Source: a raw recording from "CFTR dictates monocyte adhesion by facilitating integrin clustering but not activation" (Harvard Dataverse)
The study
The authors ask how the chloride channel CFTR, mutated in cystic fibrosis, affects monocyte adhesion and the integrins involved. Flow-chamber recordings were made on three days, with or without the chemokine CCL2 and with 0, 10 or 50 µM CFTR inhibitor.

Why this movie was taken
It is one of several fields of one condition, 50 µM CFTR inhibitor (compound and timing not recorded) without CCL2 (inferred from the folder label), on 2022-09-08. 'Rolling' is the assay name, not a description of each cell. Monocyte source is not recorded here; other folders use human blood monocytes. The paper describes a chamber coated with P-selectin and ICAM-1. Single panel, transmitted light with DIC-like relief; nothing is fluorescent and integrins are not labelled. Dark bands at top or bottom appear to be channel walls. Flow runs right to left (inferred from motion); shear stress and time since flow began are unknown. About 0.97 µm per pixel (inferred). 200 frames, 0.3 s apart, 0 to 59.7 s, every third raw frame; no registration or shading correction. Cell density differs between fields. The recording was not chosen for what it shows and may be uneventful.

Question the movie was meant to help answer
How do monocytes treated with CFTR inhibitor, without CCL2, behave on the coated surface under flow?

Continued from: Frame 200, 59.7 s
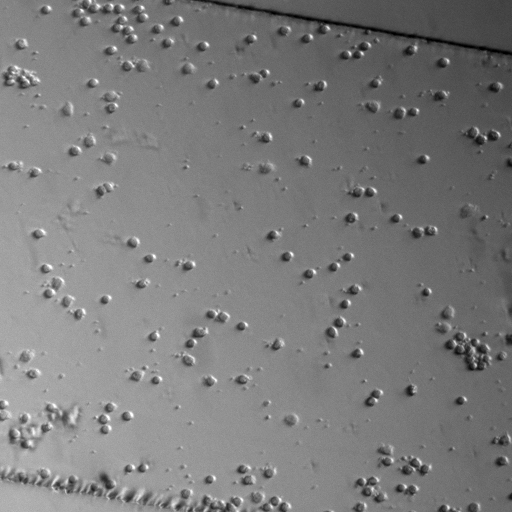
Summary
On coated surfaces like this, fast-forming P-selectin–PSGL-1 bonds let monocytes roll, while activated β2 integrins on ICAM-1 can hold them firmly. From 3.3 s the cells separated into rolling-like travellers, mostly at about 1–5 µm/s, and holders that resisted the same flow. Contact with a holder repeatedly slowed a roller and then released it (5.7–6.3, 14.1–17.4, 21.3–23.4 s), so most pauses look like obstruction or weak cell–cell bonds. The best arrest candidate, near the debris, began moving faster by 29.1 s. Some cells skipped, probably losing their bonds, travelling fast and being caught 11–35 µm downstream (31.5–31.8, 34.2–34.5, 42.0–42.3, 43.5–44.1 s). Others vanished with no match (25.2, 36.6, 40.8 s). Holding could also end: some holders crept and then left (25.2, 29.1, 49.8 s), others rolled off (about 25.5, 27 and 45 s), and the trio near the debris lost a member at 51 s. Still, roughly 85–90% of the cells that held through the first 10 s, including most broad, flat cells and both dense clusters, lasted until 59.7 s.

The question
The movie answers this partly. Under 50 µM CFTR inhibitor without CCL2, monocytes rolled slowly, skipped, detached or held their place for the whole minute. The 0.0, 26.4 and 59.7 s frames show persistent holders. The intervals 3.3–23.4 s show rolling and reversible braking, and 33.9–34.8 s gives the best view of a skip. Changes of state ran from holding toward rolling or loss: no roller clearly converted to lasting arrest on open surface, so how the holders became attached was not seen. Slow drift of unbound cells is now unlikely, because a released cell left a streak over 100 µm long. Nonspecific sticking and damage remain possible. Holding without CCL2 need not mean nonspecific adhesion: in neutrophils, P-selectin alone supports firm adhesion (PMC5291781) and can activate β2 integrins (PMC9692129). One same-day field without inhibitor shows the same two classes and a similar typical rolling speed (about 2–2.5 µm/s). Single fields, unknown shear and no integrin readout leave open what CFTR inhibition changed.

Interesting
1. Some firm-looking holders turn into rollers. One near the lower wall stays fixed for about 27 s, breaks loose as a roller touches it, rolls about 20 µm and is gone by 32.4 s; one near the upper wall does the same after about 44 s without an obvious collision. Others creep a few µm first. Their bonds may turn over slowly, an intermediate state between rolling and arrest. I am sure of the release, less of its cause. Tracking holders while blocking P-selectin or β2 integrins would test it.

2. Release has two outcomes. A skip covers about 11–35 µm before recapture, whereas the holder lost at 29.1 s streaks over 100 µm away. Partial against complete bond loss may decide which. I am fairly sure of the distances, less of the mechanism. Faster imaging at several P-selectin densities would test it.

3. Small particles cling to several holders. If they are platelets, they could strengthen capture through P-selectin. Their identity is a guess. CD41 staining and platelet depletion would test it.

